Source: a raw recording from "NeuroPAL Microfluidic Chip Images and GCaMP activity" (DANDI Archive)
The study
The collection asks how activity across identified head neurons of C. elegans represents chemical stimuli. Young adults of NeuroPAL strain OH16230 carry a colour code for naming neurons in a separate still image, and are filmed in a microfluidic chip.

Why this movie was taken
It is one of many such recordings, not chosen for its content, and may be uneventful. The semi-immobilized worm received 10 s pulses: 160 mM NaCl (salt) at 19.8-29.8 s, 2,3-pentanedione (odour) at 79.8-89.8 s and 2-butanone (odour) at 139.8-149.8 s. Nuclear GCaMP6s is in all neurons; round spots are nuclei, brighter when calcium rises. Fine specks behind the brain are probably autofluorescent gut granules. There is one grey panel, with no identity colours, clock or stimulus mark. Spinning-disk confocal, 4 volumes/s, 3 averaged per frame: 240 frames, about 0.75 s apart, 0 to 179.2 s. Each is a maximum projection of 21 planes 1.5 µm apart, so nuclei at different depths can overlap. Pixels are given as 0.267 µm; the picture is enlarged 2x and may be rotated or mirrored. Contrast is fixed, gamma 0.7; motion and bleaching are uncorrected.

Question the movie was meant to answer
Do any head nuclei change brightness around each salt or odour pulse, and if so which, when and in which direction?

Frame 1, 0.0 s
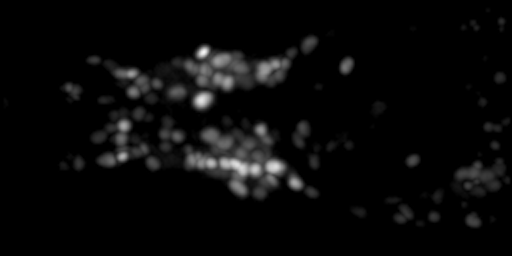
The head nervous system of *C. elegans* is at rest in buffer, about 20 s before its first stimulus. Its neuron nuclei lie in ganglia around the pharynx: a looser anterior group toward the nose, then two dense masses flanking a dark corridor that is probably the pharynx. The sparsely filled gap between the anterior and denser groups probably holds the nerve ring, whose synaptic neuropil stays dark because GCaMP6s is nuclear.

Amphid sensory neurons sample chemicals through cilia at the nose and pass signals to interneurons and motor neurons in the ring. In other work, ASEL responds to salt increases and ASER to decreases, AWA is excited by several attractive odours, and AWC is inhibited by odours such as butanone and rebounds on removal. The pulses will therefore test for both onset and offset responses, though nuclear calcium follows electrical activity with a lag.

Baseline is already uneven: one oval nucleus bordering the corridor, another at the outer edge of the same ganglion, and a row along the opposite ganglion outshine their neighbours. That may reflect tonic calcium, reporter expression or overlapping nuclei in projection; one frame cannot separate these. Without identity colours, I cannot name these cells.

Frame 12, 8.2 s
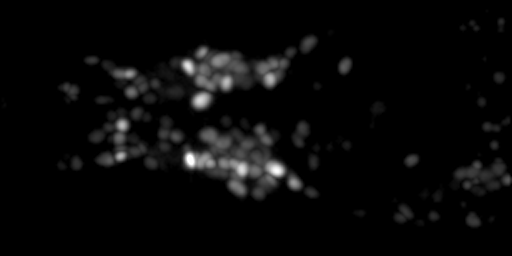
The brain switches activity state spontaneously, about 12 s before salt arrives. Between 6.7 and 8.2 s, calcium rises steeply in a nucleus at the anterior end of the bright row and in one at the matching edge of the opposite ganglion, possibly a left-right pair. Nuclei near the posterior ends of both ganglia brighten too.

Other neurons quiet down, some slightly earlier: much of the row weakens, and two nuclei just anterior to the dense ganglia fade by 8.2 s. These drops show that part of the uneven baseline was calcium rather than expression alone. The tissue shifts slightly, but neighbours changing in opposite directions argue against motion or bleaching as the main cause.

Two cells follow other timing. The opposite ganglion's outer-edge nucleus dims at 3.0-4.5 s, partly recovers near 6 s, then dims again. A corridor-side nucleus in the row's ganglion flares at 5-6 s while a small row nucleus dims, perhaps antagonistic neurons.

In other immobilized worms, opposing command and motor neuron groups alternate between forward-like and reversal-like states. This is probably such a switch, though its direction is unknown without identities. Stimulus responses must be judged against this ongoing activity.

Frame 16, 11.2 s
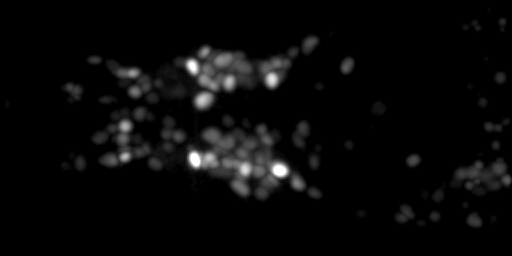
The new activity state is holding and deepening rather than passing as a brief burst, still more than 8 s before salt. Calcium keeps climbing in the anterior-edge nuclei of both dense ganglia. A nucleus near the posterior end of each ganglion climbs with them, most clearly through 9.7 s and more slowly afterward. The two brightest now clip at the display maximum, so a plateau there cannot be read. A small nucleus just behind the anterior end of the row also brightens from about 9.7 s.

The opposing group keeps falling: mid-row nuclei and the nucleus just behind the bright posterior one dim gradually, and the oval corridor nucleus loses a little.

The matched rise on both sides strengthens the case for two left-right pairs, probably command-type interneurons or their partners, which in other work are often coupled by gap junctions. The gradual climb could reflect sustained depolarization, slow nuclear calcium and indicator kinetics, or both.

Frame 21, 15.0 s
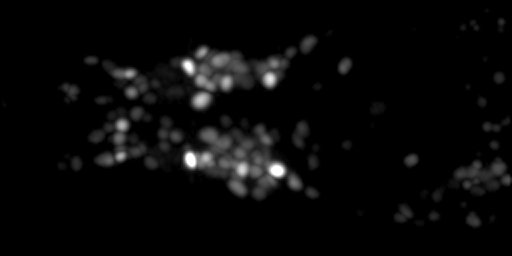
The brain settles into its new activity state: the climb of the previous seconds has largely levelled off, with no new switch about 5 s before salt. The anterior-edge and posterior nuclei of both ganglia stay bright together. The pair on the row side is clipped, but their less saturated counterparts in the opposite ganglion also stop rising clearly, which supports a real plateau. The small nucleus just behind the row's anterior end holds or softens slightly instead of rising further.

Calcium probably stays high because these neurons remain depolarized, with entry and clearance near balance. Slow nuclear calcium and GCaMP6s decay could add to this persistence, but seem less likely to hold it so steady for several seconds alone. The neurons that fell earlier do not rebound, as expected if the opposing group is still suppressed.

The whole head shifts slightly noseward without a matching brightness change. Salt will therefore reach a brain already in a sustained state, with some nuclei too bright to reveal further increases.

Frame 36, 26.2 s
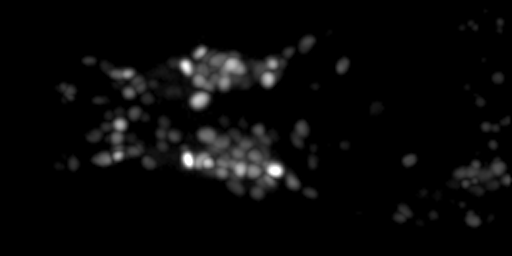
Salt's arrival is followed by changes in both directions in a few neurons, while the pre-existing brain state largely persists. A nucleus in the middle of the ganglion opposite the row starts to brighten by 21.0 s, about 1 s after the valve-timed onset, more than triples by 22.5 s and is still high at 26.2 s. A nucleus just ahead of the clipped posterior one in the row rises too, but sags sooner.

Two cells do the reverse. The large oval nucleus on the outer side of the opposite ganglion loses nearly half its signal between 20.2 and 21.7 s, then regains only part. The row ganglion's outer-edge nucleus dims over the same seconds and stays low.

The timing suggests salt-driven depolarization of some cells and suppression of others. ASEL, other amphid neurons or downstream interneurons could contribute to the rises, and ASER or another off cell to the drops; a single trial cannot exclude spontaneous coincidence.

A corridor-side nucleus in the row's ganglion flares at 21-24 s as the small row nucleus dims. It did the same at about 6 and 14 s, so salt is unlikely to be the cause. The high-state nuclei remain bright, though the unclipped posterior one sags gradually, starting before salt.

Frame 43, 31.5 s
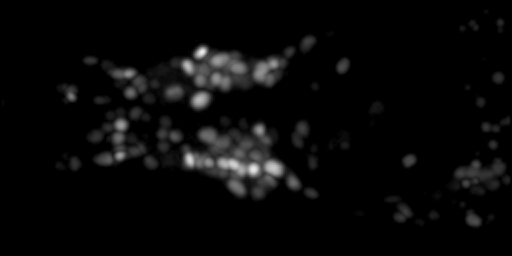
The brain switches back toward its earlier activity state, beginning before salt leaves. The anterior-edge and posterior nuclei of both ganglia are already falling by 28.5 s, and the clipped pair soon drops out of saturation. The opposing group rises by 30.0 s: mid-row nuclei, one just ahead of the row's posterior nucleus, posterior neighbours in the opposite ganglion, and a nucleus just anterior to that ganglion that faded in the first switch. These reciprocal changes suggest release from suppression as the other network loses drive. The switch may be spontaneous or promoted by salt, but its start precedes removal at 29.8 s.

The mid-ganglion nucleus that rose with salt also declines before removal, suggesting adaptation or coupling to the brain state. By contrast, both cells that dimmed in salt recover at its removal. The large oval nucleus opposite the row holds at its reduced level until 29.2 s and rises by more than half by 31.5 s; the row ganglion's outer-edge nucleus triples between 29.2 and 31.5 s. Both fit an off response, as ASER gives in other work, though the ongoing switch could also drive them.

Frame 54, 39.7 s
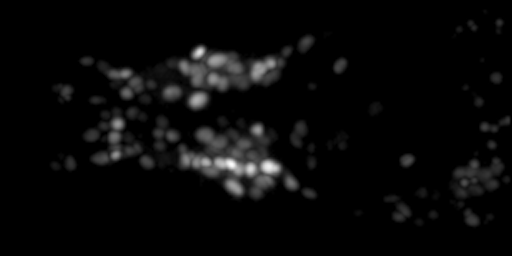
The brain completes its switch back to the earlier activity state, almost 10 s after salt removal. The two anterior-edge nuclei of the dense ganglia keep losing calcium together until about 36 s, then decline only slowly. The posterior high-state nuclei had lost most of theirs by 33-34 s. The slow, graded decline probably reflects these cells repolarizing while nuclear calcium and GCaMP6s lag behind.

The opposing group holds or gains: the nucleus just behind the row's posterior one and a mid-row nucleus are brightest by 38-40 s, as expected once suppression lifts. The large oval nucleus that salt had dimmed keeps rising until about 35 s, to well above its pre-salt level, which looks like rebound. The row ganglion's outer-edge nucleus gains further and stays up. Neither is easily separated from the state change.

The corridor-side nucleus flares again at 32-35 s while the small row nucleus dims, then both reverse. Adjacent nuclei hold steady, and the projection spans the sampled depth of the head, so these are more likely antagonistic neurons alternating on a roughly 8-11 s rhythm than cells moving in depth.

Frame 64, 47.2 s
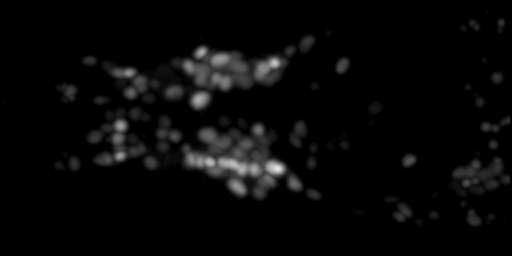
The brain begins to drift from the settled state, with no stimulus present and more than 15 s after salt. Opposing-group neurons lose calcium gradually: the brightest mid-row nucleus fades from about 40 s, while the opposite ganglion's outer-edge nucleus and a nucleus just anterior to that ganglion weaken. From about 44-45 s, calcium rises in a small posterior nucleus of that ganglion and in the rearmost of two overlapping nuclei at the row's posterior end, whose front neighbour dims. Both had also peaked together near 38 s. They may be a left-right pair under shared drive, but the anterior-edge nuclei do not clearly join them, so this is not yet a full network switch. A late salt effect is possible; spontaneous activity seems likelier.

The corridor-side nucleus in the row's ganglion flares once more at 41.2-43.5 s while the small row nucleus dims, and both reverse by 45.0 s, about 9 s after the previous cycle. The small row nucleus recovers together with the posterior pair, opposite in phase to the corridor-side cell. This regular alternation across both ganglia fits antagonistic neurons such as head motor neurons; SMDD and SMDV alternate in this way in other NeuroPAL recordings [PMC13661047].

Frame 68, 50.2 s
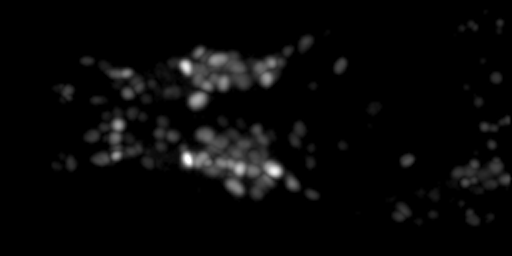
The brain now switches fully into the activity state it held around salt, almost 19 s after salt ended and with no stimulus present. Calcium rises together in the anterior-edge nuclei of both dense ganglia from 48.7 s, and the row-side one is clipped by 50.2 s. The posterior nucleus on the corridor side of the opposite ganglion follows, as does a small nucleus near the oval corridor cell; the row's posterior cluster brightens last.

The opposing group gives way over the same seconds, starting slightly earlier. Mid-row nuclei, the opposite ganglion's outer-edge nucleus and the cells just anterior to both ganglia dim, while the oval corridor nucleus barely changes. Recurrence of the same coalition supports a spontaneous switch through shared excitation and mutual inhibition, rather than a salt-specific response.

The small posterior nucleus that rose at 45-47 s fades as the switch begins. It peaked at 29, 38 and 47 s, so it probably follows the faster rhythm rather than either coalition.

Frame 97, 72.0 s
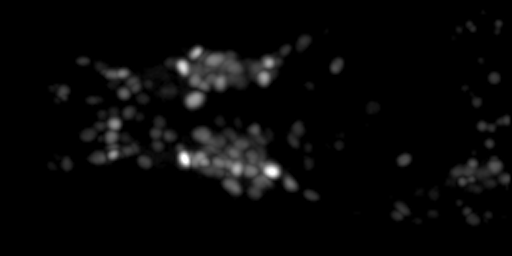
The brain holds the high state it entered near 50 s for more than 20 s without a stimulus, so the state appears to sustain itself, probably through recurrent excitation and persistent depolarization. The row's posterior nucleus completes its rise and clips by 54.0 s, and the row's anterior-edge nucleus stays clipped. Their unsaturated counterparts in the opposite ganglion crest at about 54-58 s and then sag slowly. A nucleus just behind the row's anterior end also peaks early and softens. This partial decline probably reflects adaptation or weakening drive; bleaching could contribute.

The opposing group stays low in the mid-row, but not everywhere. In the opposite ganglion, the outer-edge nucleus, which weakened before the switch, regains calcium from about 61.5 s. A small posterior nucleus there dips by 57.7 s and recovers by 64.5-72 s. Some neurons therefore escape suppression while the high state persists, making the two-state description too strict. The odour, due at 79.8 s, will meet a brain already drifting.

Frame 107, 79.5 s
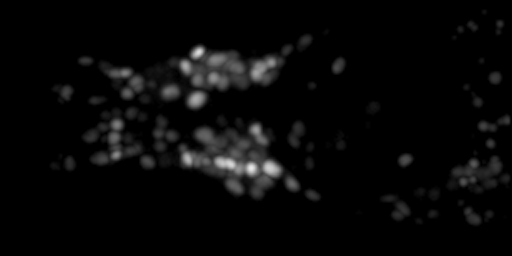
The brain switches back to its low-calcium counterpart state just before the odour is due, so this change cannot be a response to 2,3-pentanedione. The anterior-edge nuclei of both dense ganglia start to fall at about 74-75.7 s, and the clipped pair in the row loses saturation by 77.2 s. The opposing group rises most steeply between 75.7 and 77.2 s: two mid-row nuclei, the one just ahead of the row's posterior nucleus, a posterior cell in the opposite ganglion and the cell just anterior to it.

The same coalition took over near the end of salt. Its return now, after a high state of about 28 s against about 23 s before, weakens the idea that salt caused that switch and favours an intrinsic cycle, perhaps adaptation followed by release from mutual inhibition.

The oval corridor nucleus stays steady. The opposite ganglion's small posterior nucleus peaks near 76.5 s, during the takeover, as it did near 29 s. At 79.5 s the corridor-side nucleus flares as a small row nucleus dims, another turn of their alternation. Odour responses must be judged against this ongoing transition.

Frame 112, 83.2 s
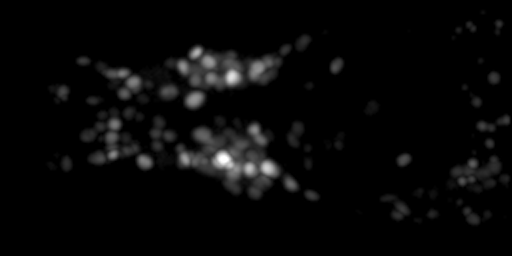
2,3-Pentanedione has probably reached the worm and excites a matched pair of neurons, the clearest stimulus-locked response so far. Neither cell has changed at 80.2 s. By 81.0 s, about 1.2 s after onset, calcium jumps in a corridor-side nucleus midway along the opposite ganglion and in one overlapping the mid-row nuclei on its inner side. Both peak by about 81.7-82.5 s, with the row-side cell clipped, and are still well above baseline at 83.2 s.

Their speed and left-right symmetry fit sensory neurons. AWA is a candidate, as it helps detect moderate doses of this odour in other work [PMC8045692], but ASH or downstream interneurons are possible.

Cells just anterior to both ganglia, another matched pair, also rise from 81.0 s, and one more nucleus of the opposite ganglion by 81.7 s, perhaps by downstream recruitment.

Other cells are suppressed at the same moment. The large oval nucleus that salt dimmed is steady until 80.2 s, then drops by a quarter by 81.0 s and keeps falling. The row's outer-edge nucleus also loses about half its signal, so AWC, which senses this odour, is a candidate for either. The opposite ganglion's outer-edge nucleus was already fading when odour arrived, and the row's anterior-edge nucleus continues its pre-odour decline.

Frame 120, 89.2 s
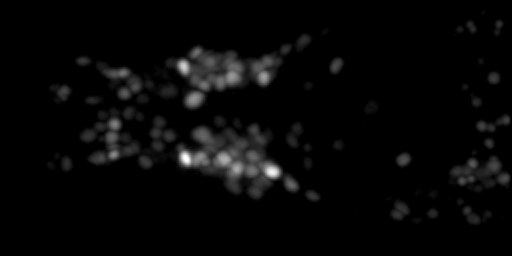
The odour response fades to under half its peak while 2,3-pentanedione is still present, and the brain returns to its high state before removal at 89.8 s. The matched pair excited at onset declines from about 82-84 s, with the row-side cell out of saturation by 85.5-86.2 s, yet both stay clearly raised at 89.2 s. Sensory adaptation is likely, with indicator decay smoothing the fall. The large oval nucleus suppressed at onset keeps sinking to about a third of its pre-odour level, and the row's outer-edge nucleus stays low, so inhibition persists as excitation adapts.

The opposing group gives way first: the nucleus just ahead of the row's posterior cluster dims by 85.5 s, and cells just anterior to both ganglia fade by 86-87 s. Calcium then rises in both anterior-edge nuclei from 86.2 s, and in both posterior clusters by 87-88.5 s, where bright nuclei replace dimming neighbours. A small nucleus beside the oval corridor cell joins them, as it did near 50 s.

The low state lasted only about 10 s, versus nearly 20 s before, so odour may have hastened this switch; spontaneous variation remains possible.

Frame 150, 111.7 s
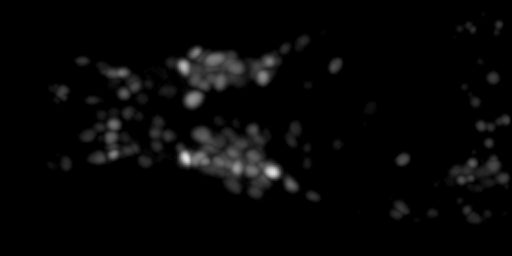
Removal of 2,3-pentanedione ends the odour-excited pair's response and releases a suppressed cell, while the brain holds its high state for more than 20 s. The pair, still at about 40% of its peak rise at 89.2 s, drops faster from 90 s and is near baseline by 93-94 s, so the odour had been sustaining it. There is no rebound.

The large oval nucleus toward the outer side of the opposite ganglion does the opposite: it triples between 89.2 and 92.2 s, overshoots its pre-odour level and stays up. It also dimmed in salt and recovered at salt removal, so it is the best off-responding candidate so far. The row's outer-edge nucleus, also dimmed by both stimuli, does not recover. A nucleus just behind the oval one and a similarly placed one in the row peak near 97 s, then fade; the state switch could also recruit those.

The opposite ganglion's outer-edge and small posterior nuclei regain calcium during this high state, much as they did in the stimulus-free one, which favours intrinsic dynamics.

The anterior-edge nuclei then sag slowly in both ganglia, and the row's posterior cell weakens too, by about 30% over 93-117 s against roughly 5-15% in steady nuclei. Adaptation or waning drive therefore adds to bleaching. No reverse switch has begun by 111.7 s.

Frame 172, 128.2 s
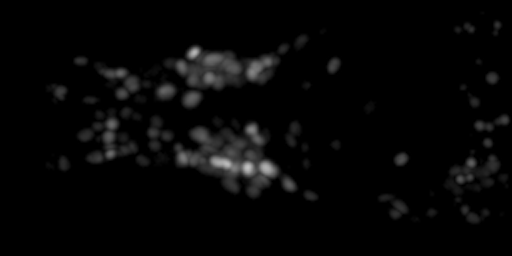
The brain leaves its high state spontaneously, more than 30 s after 2,3-pentanedione ended and over 10 s before butanone. Both anterior-edge nuclei sag slowly until about 120 s, then lose calcium faster. The posterior high-state nuclei in both ganglia dim by 123.0 s. The opposing group then takes over, mostly between 123.0 and 125.2 s: mid-row nuclei, the one just ahead of the row's posterior nucleus, a posterior neighbour in the opposite ganglion and the cell just anterior to it. Slow decline followed by rapid reciprocal change fits fading drive that finally releases mutual inhibition.

This high state lasted about 36 s, against about 23 and 28 s before, so the cycle I proposed has no fixed period; odour may have prolonged it, or durations simply vary.

The opposite ganglion's small posterior nucleus peaks at 123-125 s, then fades by 128.2 s. It peaked at both earlier takeovers by the opposing group as well, so it may mark this transition. The corridor-side nucleus flares again near 118-120 and 128-129 s, so its alternation with the small row nucleus continues in both states. The row's outer-edge nucleus is still low.

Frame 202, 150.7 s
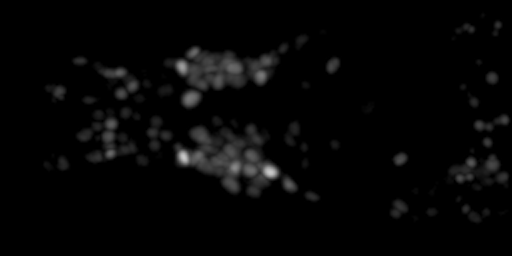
Butanone meets a brain that has already switched back to its high state. Between 131 and 135.7 s, the opposing group fades as both anterior-edge nuclei brighten; the posterior high-state cells follow by 135-139.5 s. This low state lasted only about 11 s without odour, weakening my suggestion that pentanedione hastened the switch near 86 s.

Between 141.0 and 141.7 s, about 1-2 s after onset, butanone excites several neurons in matched pairs. The mid-ganglion pair is the one pentanedione excited; here it responds less strongly and is almost back to baseline by 145-146 s. Two further pairs last through the pulse: nuclei just behind the anterior edge of both dense ganglia and a pair nearest the nose. They peak at 142.5 s, settle to about half, and fall promptly once odour ends, so brief and sustained responders coexist. The nose-end pair was silent in salt and pentanedione, which argues against flow alone driving it.

The large oval nucleus opposite the row dims from 141.0 s, as in both earlier pulses, and has not recovered by 150.7 s. The row's outer-edge nucleus gives a slight rise near 139-141 s that is lost in odour, and has just begun to brighten at 150.7 s.

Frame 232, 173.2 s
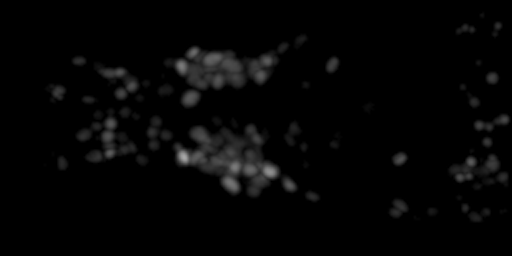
Butanone removal is followed by a likely off response in the row ganglion's outer-edge nucleus, while the brain stays in its high state. This nucleus starts to brighten about 1 s after washout, triples by 153.7 s and remains bright to 173.2 s. It also dimmed in salt and pentanedione and recovered at salt removal, but not after pentanedione. It may be a sensory cell inhibited by stimuli. AWC is a candidate: in other work only AWC-ON of the pair senses butanone [PMC2213652], which could make the response one-sided. Spontaneous activation cannot be excluded in a single trial.

The large oval nucleus toward the outer side of the opposite ganglion, dimmed by butanone, recovers slowly from about 155 s and more than doubles by 173 s. It rebounded within 2-3 s after salt and pentanedione, so its off response to butanone is weak or delayed. A posterior nucleus of the row ganglion fires two transients, peaking near 158 and 166 s, then fades.

The anterior-edge and posterior high-state cells sag in both ganglia, mostly more than steady nuclei do, so adaptation or waning drive probably adds to bleaching. The mid-row group has not taken over, so there is no reverse switch yet.

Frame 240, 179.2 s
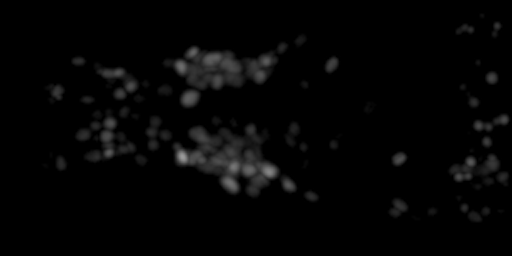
The brain stays in its high state to the end, almost 30 s after butanone left. Both anterior-edge nuclei and the row's posterior nucleus lose a little more calcium, while the mid-row group shows no takeover. This state has lasted about 45 s, longer than the earlier three, so slow decline alone does not set when a switch comes. Mutual inhibition probably still holds the opposing group down, and bleaching may add to the sag.

The corridor-side neuron near the row ganglion's posterior end flares once more at about 173-174 s and fades by 176 s as its neighbours hold. This is the latest of its recurrent brief flares, now smaller, not a lasting loss of drive.

The outer-edge nucleus remains bright, so its post-butanone rise is sustained rather than a brief rebound. Overall, the matched onset response to pentanedione is the strongest stimulus response, and butanone re-excites the same pair. The large oval nucleus, dimmed in all three pulses, is the strongest inhibited candidate. Each stimulus was given once, and spontaneous network switching dominates the recording.

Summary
This worm's head network alternates between two opposing coalitions of neurons, and chemical responses ride on that rhythm. The anterior-edge and posterior nuclei of both dense ganglia form a high-state group. Mid-row nuclei and several partners form the opposing group. The high state began near 7-8 s, 49-50 s, 86-88 s and 132-136 s. It gave way near 28-31 s, 75-77 s and 123-125 s, and the last one persisted to the end. Several switches occurred without a stimulus, so shared excitation and mutual inhibition probably generate them, with slow adaptation or waning drive preceding release. A faster alternation, roughly every 8-11 s early on and less regular later, runs between a corridor-side nucleus and a small row nucleus in both states.

Each pulse excited some neurons and suppressed others. Salt raised a few nuclei from 21.0 s. Pentanedione excited a left-right pair at 81.0 s, which faded to under half before removal and ended with it. Butanone re-excited that pair briefly and two further pairs for the whole pulse. A large oval nucleus opposite the row dimmed in all three. The oval corridor nucleus never joined the switching and lost about two thirds of its signal, as did some other steady nuclei, so bleaching is substantial.

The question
Answered in part: nuclei change brightness around each pulse, but they cannot be named.

- Salt: a mid-ganglion nucleus opposite the row and one near the row's posterior end brighten (21.0-26.2 s). The large oval nucleus and the row's outer-edge nucleus dim at onset and recover at removal (30-35 s), when a state switch overlaps.
- Pentanedione: a matched mid-ganglion pair jumps between 80.2 and 81.0 s and peaks by 82.5 s, with a smaller anterior pair. This is the strongest response. The large oval nucleus drops at onset and rebounds between 90 and 92 s; the row's outer-edge nucleus dims and stays low.
- Butanone: the same mid-ganglion pair rises at 141.0-141.7 s and adapts within about 4 s. A pair behind the anterior edges and a nose-end pair stay raised until removal. The large oval nucleus dims; the row's outer-edge nucleus rises from 150.7 s, triples by 153.7 s.

With one trial each, spontaneous coincidence remains possible, least so for the matched pairs.

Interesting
1. The high state lengthened (about 23, 28, 36 and over 45 s), while low states lasted roughly 18, 10 and 11 s. Arousal, accumulated stimulation or light exposure could bias the network, or this may be chance. I am confident of the switching but unsure of the trend. Longer stimulus-free recordings at different light doses, with NeuroPAL identities, would test it.

2. Two cells behave like stimulus-inhibited sensory neurons, but differently. The large oval nucleus rebounds within 2-3 s of salt and pentanedione removal yet only slowly after butanone; the row's outer-edge nucleus recovers after salt and butanone but not pentanedione. In other work AWC-OFF senses pentanedione and AWC-ON butanone [PMC2213652], so the two AWC cells are tempting candidates, though salt suppression is not explained by this. Confidence is moderate for inhibition and low for identity. Identify them, then repeat randomized pulses with buffer controls and in transmission-defective *unc-13* mutants.

3. The fast alternation resembles antagonistic head motor neurons such as SMDD and SMDV, which are anticorrelated and faster than the command-neuron cycle in other NeuroPAL recordings [PMC13661047]. A small posterior nucleus opposite the row runs against the corridor-side cell and peaked at all three high-to-low switches (29, 76 and 124 s), so the fast rhythm may influence when switches occur, or merely coincide. Confidence is moderate for the alternation and low for the link; identities and optogenetic silencing would test it.

